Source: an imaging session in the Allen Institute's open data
# Two gratings trade places in the visual cortex of a running mouse

Over one hour, the neurons that signalled one pattern of vertical stripes in this mouse's visual cortex came to signal its black-and-white reverse, and the neurons for the reverse took over the original. The swap looks like rapid rewiring, but it probably needed none. The neurons kept their relations to one another throughout, and behaved as though the image were slowly sliding across the retina.

The swap could be seen because of a more basic property. A motionless image held a large part of this circuit in a steady pattern of activity that depended on exactly where the stripes lay. That pattern did not fade while the image stayed on. When the image was replaced, the pattern lingered for more than ten seconds as its own negative.

## The circuit and the experiment

Primary visual cortex (V1) receives the retinal image through the thalamus, mainly in layer 4, which passes it up to layers 2 and 3. Many V1 neurons prefer edges of one orientation. The classical "simple" cells also care about phase, meaning where the light and dark bars fall within the patch of the world they see. "Complex" cells respond to the right orientation wherever the bars fall.

The mouse was a four-month-old female whose neurons, excitatory and inhibitory alike, carried the calcium indicator jGCaMP8s, targeted to their cell bodies. Eight planes of V1, each 400 µm wide and lying 38 to 316 µm deep, were imaged 9.5 times a second, giving 3,793 neurons. Activity is given as percent change in fluorescence, an indirect measure of firing.

She was at the first stage of change-detection training in which water must be earned (Groblewski et al., 2020, Frontiers in Behavioral Neuroscience). A stationary grating stayed on the screen, typically for 8 s and at most for 41 s, and then switched between vertical and horizontal with no gap. A lick within a second earned water, and licking too early postponed the change. Each orientation came in two versions, which I take to be the same bars with black and white exchanged. The hour held 361 changes. Of these, 23 brought free water, at the start or after a run of misses, and count as neither hits nor misses. Five minutes of blank screen came before and after the task, and a repeated 30-second movie ended the session.

Her head was fixed, but she ran on a disc faster than 20 cm/s for 70% of the task. Measurements of sustained activity below come from running periods unless stated otherwise. No pupil or gaze measurements were available, so everything said about the eye is inference.

## 1. Neurons hold a steady signal for where the bars lie

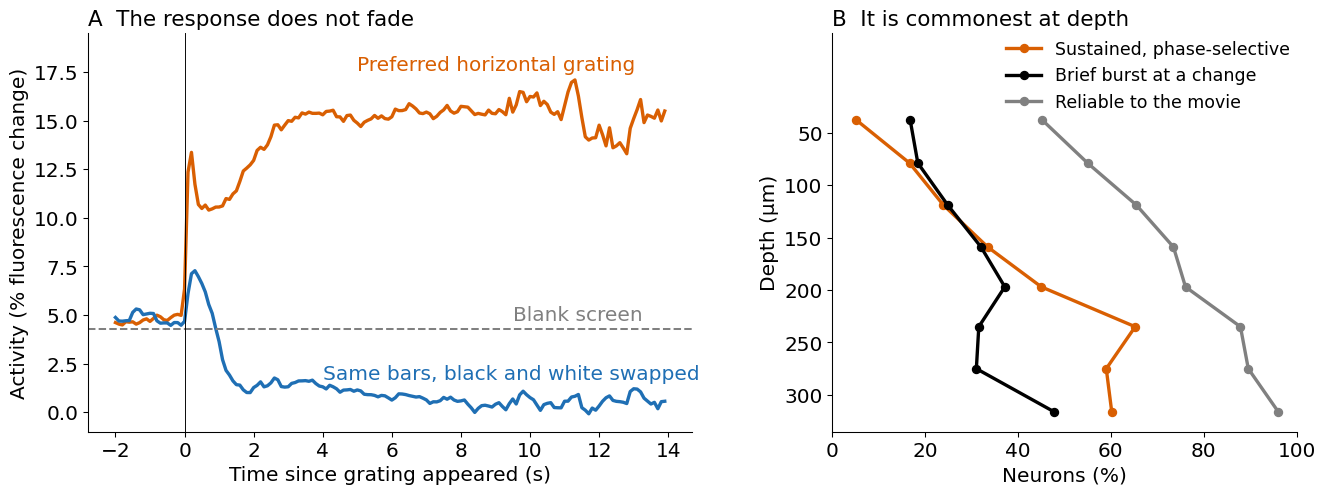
A change set off a brief burst in 31% of neurons, beginning within about 75 ms. The activity that followed lasted far longer. In 1,056 neurons that told the two horizontal gratings apart, the preferred version raised activity from its blank-screen level of 4% to 14% at 2–4 s (panel A, which shows presentations not used to choose the neurons). Activity was 16% at 10–15 s. The contrast between the two gratings also held up across the whole population, with no neurons selected.

The reversed grating pushed the same neurons below their blank-screen level, to about 1%. This dependence on phase was the rule. Of 542 neurons strongly driven by one horizontal grating, only 10% responded even half as well to the other, and 63% were less active than with a blank screen (about half, in uncorrected fluorescence). The signal came from the cell bodies themselves: in the surrounding mesh of axons and dendrites it was only 6% as large.

This is how simple cells are expected to behave, with light exciting a region where darkness withdraws excitation or recruits inhibition. Very little of the sustained activity looked like that of complex cells. Lack of fading has been reported for moving gratings in awake mice (Keller et al., 2017, eLife), and locomotion makes V1 responses more sustained (Horrocks et al., 2024, Nature Communications). Running helped here but was not required, since the phase signal kept about two thirds of its size when the mouse stood still. Tiny eye movements may also have kept refreshing the image.

## 2. The steady signal is commonest in the deeper planes

In all, 43% of neurons were phase-selective, meaning that phase predicted at least a fifth of the variation in their sustained activity across horizontal or across vertical presentations. (For vertical bars, phase was read from other neurons, as the next section explains.) The share climbed steeply with depth (panel B above). It was 5% among the sparse neurons of layer 1, 21% at 79–119 µm and 62% at 235–316 µm.

Upper neurons were less visually driven in general, which explains part of this. Reliable movie responses rose from 61% to 91% of neurons between the same two depth ranges, and bursts at a change rose from 22% to 35%. But even among the neurons that followed the movie most reliably, 29% of upper cells were phase-selective against 64% of deep ones.

The gradient may reflect closeness to the thalamic input. The 235 µm plane had the smallest and most numerous cell bodies, as layer 4 does. But layers were not confirmed anatomically, and the much larger cells at 316 µm were about as often phase-selective. My guess is that the input layers keep a running copy of the image, while the upper layers pass on a much sparser version of it.

## 3. Two vertical gratings produce a whole ring of activity patterns

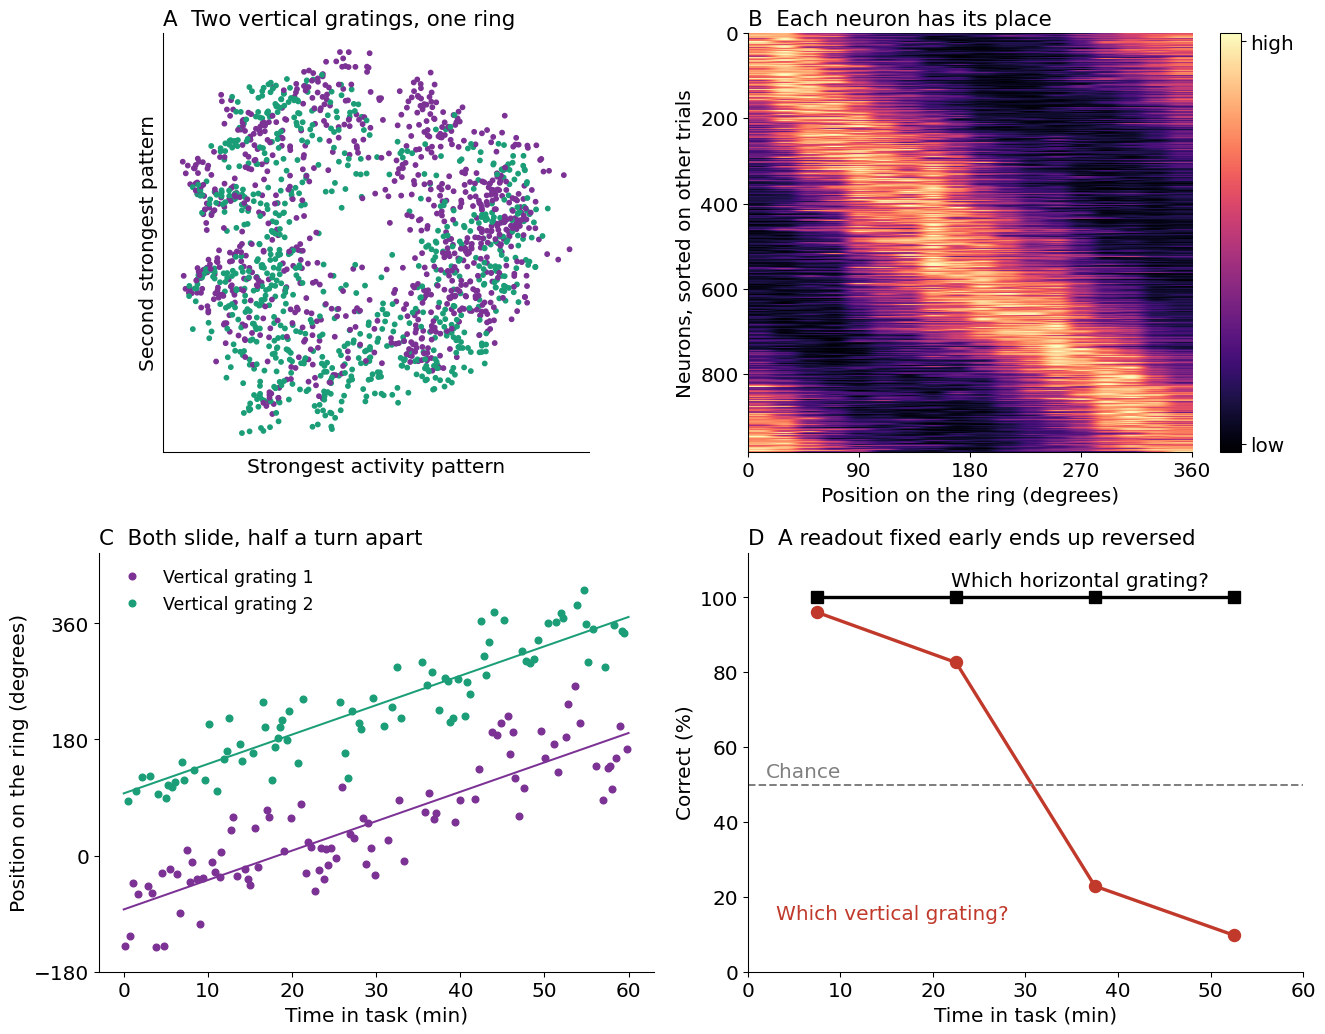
The two horizontal gratings evoked two separate clusters of patterns, as two images should. The vertical gratings evoked a continuous family of patterns that closed into a ring, and both gratings visited all of it (panel A, where each dot is half a second and colour marks the grating). A ring is what phase-selective neurons should produce if the bars take every possible position, because a grating shifted by one full cycle is the same grating again.

A quarter of all neurons, 983, had a clear preferred place on the ring, and together they covered it (panel B). Their activity averaged 27% at that place and about zero on the opposite side. Position on the ring predicted a median 33% of their variation between presentations. Which of the two gratings was on the screen, taken over the whole hour, predicted almost none.

The whole imaged column shared this position. Neurons in the upper five planes and in the lower three traced out the ring independently, and agreed to a median of 9°, where unrelated signals would differ by 90°. Neighbouring neurons had almost unrelated preferences, so the ring was not a wave of brightness crossing the tissue.

During steady running the population typically moved only 3° around the ring in a second. Occasionally, upper and lower neurons jumped together by more than 45° under an unchanged image. They did so in 4% of one-second intervals of steady running, and in 33% of intervals in which the mouse accelerated sharply. Coincidence would give 0.1% and 9%.

Eye movements are the likely cause. In head-fixed mice, 97% of rapid eye movements are roughly horizontal (King et al., 2023, eNeuro). A sideways movement carries vertical bars across a neuron's receptive field, but leaves horizontal bars where they were. That would explain why only the vertical gratings filled a ring.

## 4. A slow slide exchanges the neurons for the two gratings

Beneath the jumps, the population crept around the ring, unevenly but mostly in one direction, by about 270° over the hour (panel C above). The two vertical gratings moved at nearly the same rate, 4.4° and 4.7° per minute, and stayed 180° apart. That is the spacing expected of an image and its reverse, and it was not imposed in finding the ring. None of 1,000 shuffles of presentation order gave a comparable trend. The slide was clear only during running: when she stood still, the population lay a median of 71° from the trend, against 35° when she ran.

Each grating therefore came to evoke the pattern that the other had evoked earlier. A readout that learned to tell them apart in the first 15 minutes was 96% correct on unseen presentations from that period. In the last 15 minutes it was right on 4 of 41, far worse than guessing (panel D). Readouts for the two horizontal gratings, and for vertical against horizontal, stayed at 100%. The distinction that earned water was never at risk.

The horizontal patterns did change too, turning by about 70° along two opposite arcs of their own. The pattern separating the two horizontal gratings correlated at only 0.34 between the first and last quarter hours, against more than 0.8 within either. For the vertical pair the correlation was −0.69, a true reversal.

The neurons kept their order on the ring, with preferred places differing by a median of 10° between the two halves of the hour. The imaging planes moved no more than 1.5 µm in depth, and uncorrected fluorescence showed the same swap. The mouse ran more slowly as the hour went on, but her speed while running did not explain departures from the trend.

The simplest reading is that her usual direction of gaze while running shifted sideways by about one and a half bar widths, perhaps with a smaller vertical shift, as her state changed. That would be a large movement, and without eye tracking I cannot exclude an unlogged shift in the display or a coordinated change in the brain. Other work shows that behavioural changes can pass for drift in a neural code (Sadeh and Clopath, 2022, eLife). Here a single shared variable was enough to reverse the apparent preferences of the population.

## 5. The previous grating persists as a negative

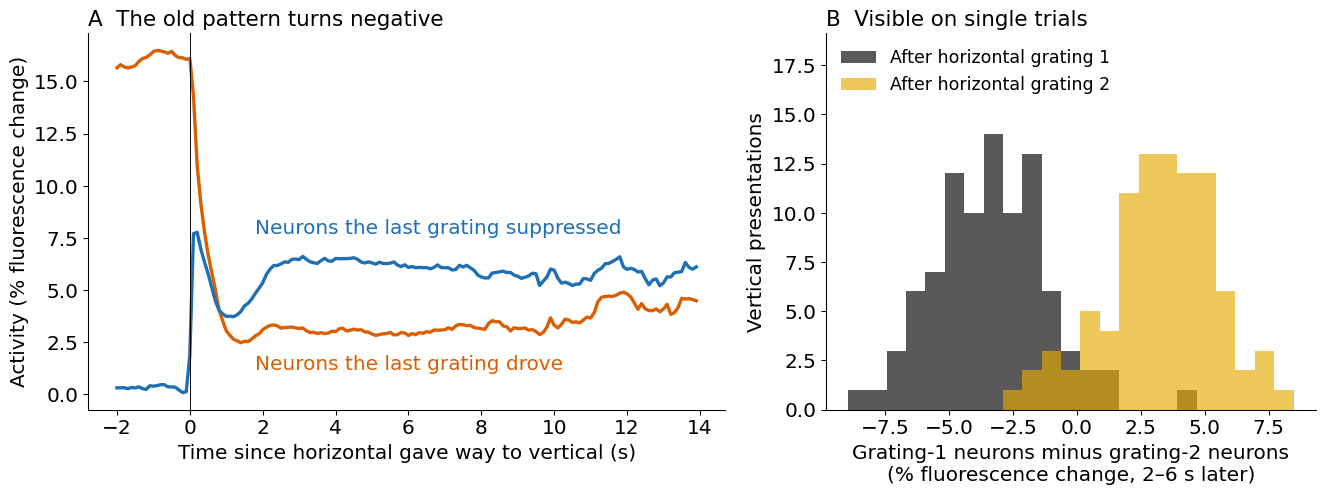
When a horizontal grating gave way to a vertical one, the neurons it had driven fell quiet, and those it had suppressed became more active. The two groups crossed after 0.8 s and stayed reversed (panel A). At 2–6 s, the previously driven neurons averaged 3.1% and the previously suppressed ones 6.3%. This negative copy was 23% as strong as the original signal, and 82% of the 1,056 neurons leaned in the reversed direction.

It was clear on single trials (panel B). With a vertical grating on the screen, the balance between the two groups revealed which horizontal grating had come before on 93% of 181 presentations. At 10–15 s the trace had roughly halved but still did so on 85% of 40 presentations, and it was no longer reliable in the 19 that lasted longer. Vertical gratings left a negative as well. During the next horizontal grating, the ring neurons leaned toward a position 176° from the one they had just held.

The trace grew with exposure, from 19% of the original signal after gratings shorter than 8 s to 30% after those longer than 12 s. The horizontal grating before last, gone for about 20 s, still contributed 7%. The grating yet to come, a check for chance effects, contributed an insignificant 2%. The negative was strongest at 235–275 µm and only about a quarter as strong at 79–119 µm. It was present whether the mouse ran or stood, and whether or not she licked. Lingering indicator fluorescence cannot explain it, because that would leave a positive copy.

These are the properties of a negative afterimage, which in people is attributed largely to local adaptation in the retina. Fatigue of driven cortical neurons and rebound of suppressed ones could also contribute. The puzzle is that the original response never faded, although something in the pathway was evidently adapting. One guess is that slowly rising cortical gain offsets a weakening input, so the adaptation shows only when the image is removed.

## 6. Without an image, the ring almost disappears

Some circuits, such as the head-direction system, sustain a ring of activity on their own. This one did not. With a blank screen, shared fluctuations along the ring had less than 2% of the variance they had under vertical gratings.

A faint imprint remained. Under vertical gratings, pairs of neurons with similar preferred places had an average correlation of 0.24, and pairs with opposite places −0.20. With a blank screen the values were 0.02 and 0.006. This small difference exceeded all 200 shuffles after allowing for running speed and overall activity. It was present before the task, and was only slightly larger afterward.

Neurons that like the same bar position thus share a little activity in the absence of bars, probably through common thalamic input or connections with one another. The strong opposition between opposite phases appears only when an image imposes it.

## 7. V1 and the legs keep registering changes after licking stops

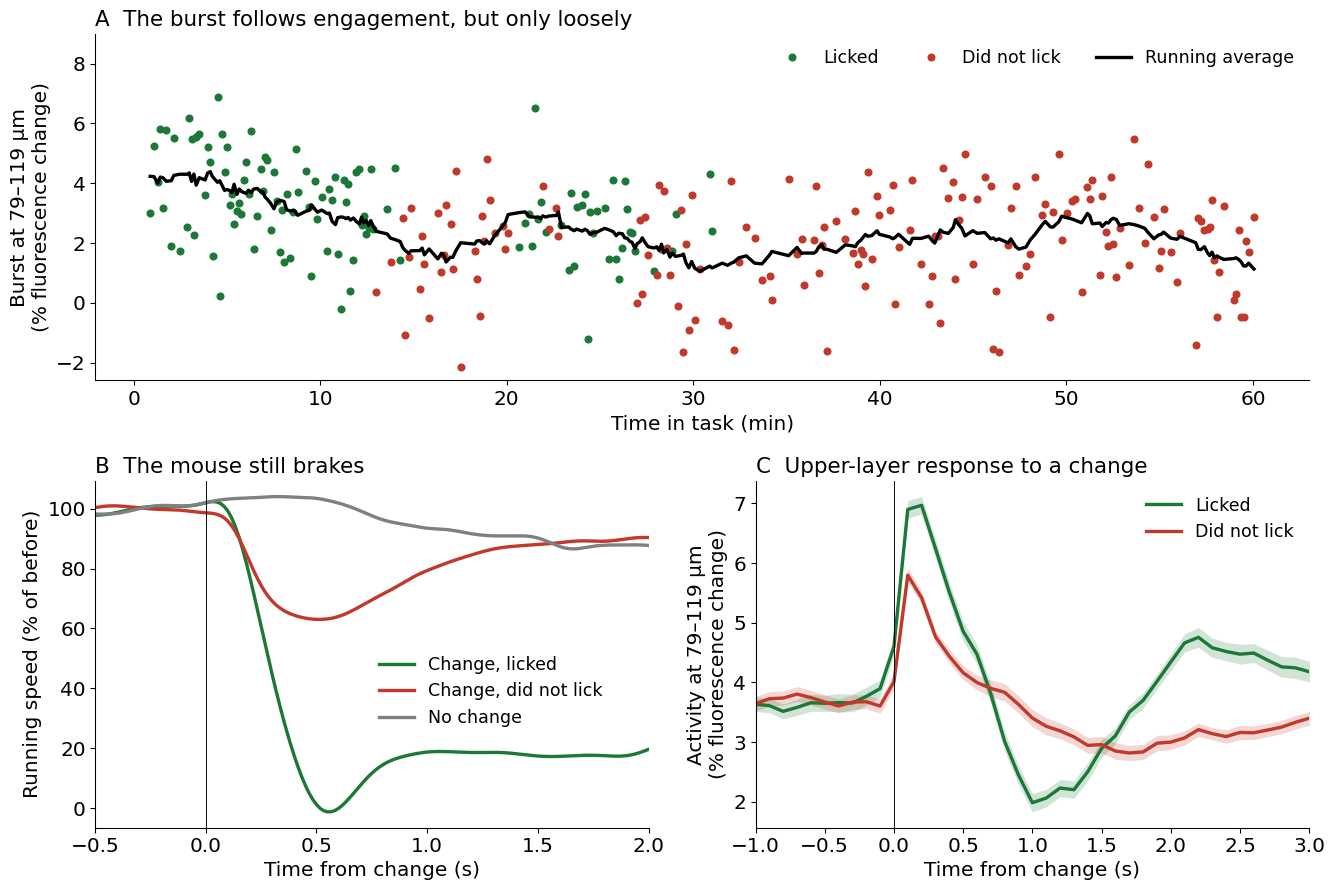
The mouse already knew the task. She licked for 83 of 85 changes in the first 14 minutes, with a median reaction time over the session of 0.62 s. She then lapsed for six minutes (2 of 36), resumed (32 of 37), and largely quit after minute 27 (6 of 180). Early licks cut short 123 of the 533 trials. But she never licked in response to the 49 sham changes, moments when a change was due and the image stayed the same, although only 16 fell in periods when she was working.

V1 did not lose the changes she ignored. Activity in the first 0.2 s signalled a change on 214 of 215 misses, with 3 false alarms among the 49 shams, and identified the new orientation every time. Her legs responded too (panel B). She slowed by at least a fifth on 65% of the missed changes that came while she was running, against 17% of shams. Her speed had fallen by a tenth at about 0.17 s on both hits and misses. This braking may be a learned preparation to drink or a simple reflex to a sudden visual event. Either way, most misses were not failures to register the change.

The burst did vary with engagement. On running trials it was 3.2% before a lick and 2.0% on misses at 79–119 µm (panel C), and 3.9% against 2.9% in the deep planes. The difference survived allowance for speed, grating and elapsed time, although hits and misses came in long blocks, so slow changes of state cannot be fully separated from licking.

Three results argue against calling it a decision signal. First, the upper-layer burst followed her performance only loosely (panel A). It shrank from 4.0% to 3.0% over the first 14 minutes, while she licked for nearly every change, and did not clearly regrow when she resumed. After she quit it wandered, reaching 2.8% at minutes 50–55 with no return to work and falling to 1.5% by the end. Second, in the deep planes, peak activity was almost the same on hits and misses, and the difference lay mainly in the level beforehand. Third, movement mattered at least as much as licking. On misses when she was standing still, the upper-layer burst rose as usual but was cut off within about 0.15 s, so that it averaged only about 0.5%. My guess is that arousal sets the size and length of the burst, while the choice to lick is made elsewhere.

## What this circuit appears to do

In this one mouse, early in training, the upper third of a millimetre of V1 carried three signals at once: a brief announcement that the image had changed, a steady account of where its bars lay, and a weaker negative of what had been there before. All three continued when she stopped working for water. If the eye explains the slide, the steady account is tied to the retina and not to the screen. Any downstream circuit that needs to recognise the same image an hour later must then either pool across phases or know where the eye is pointing.

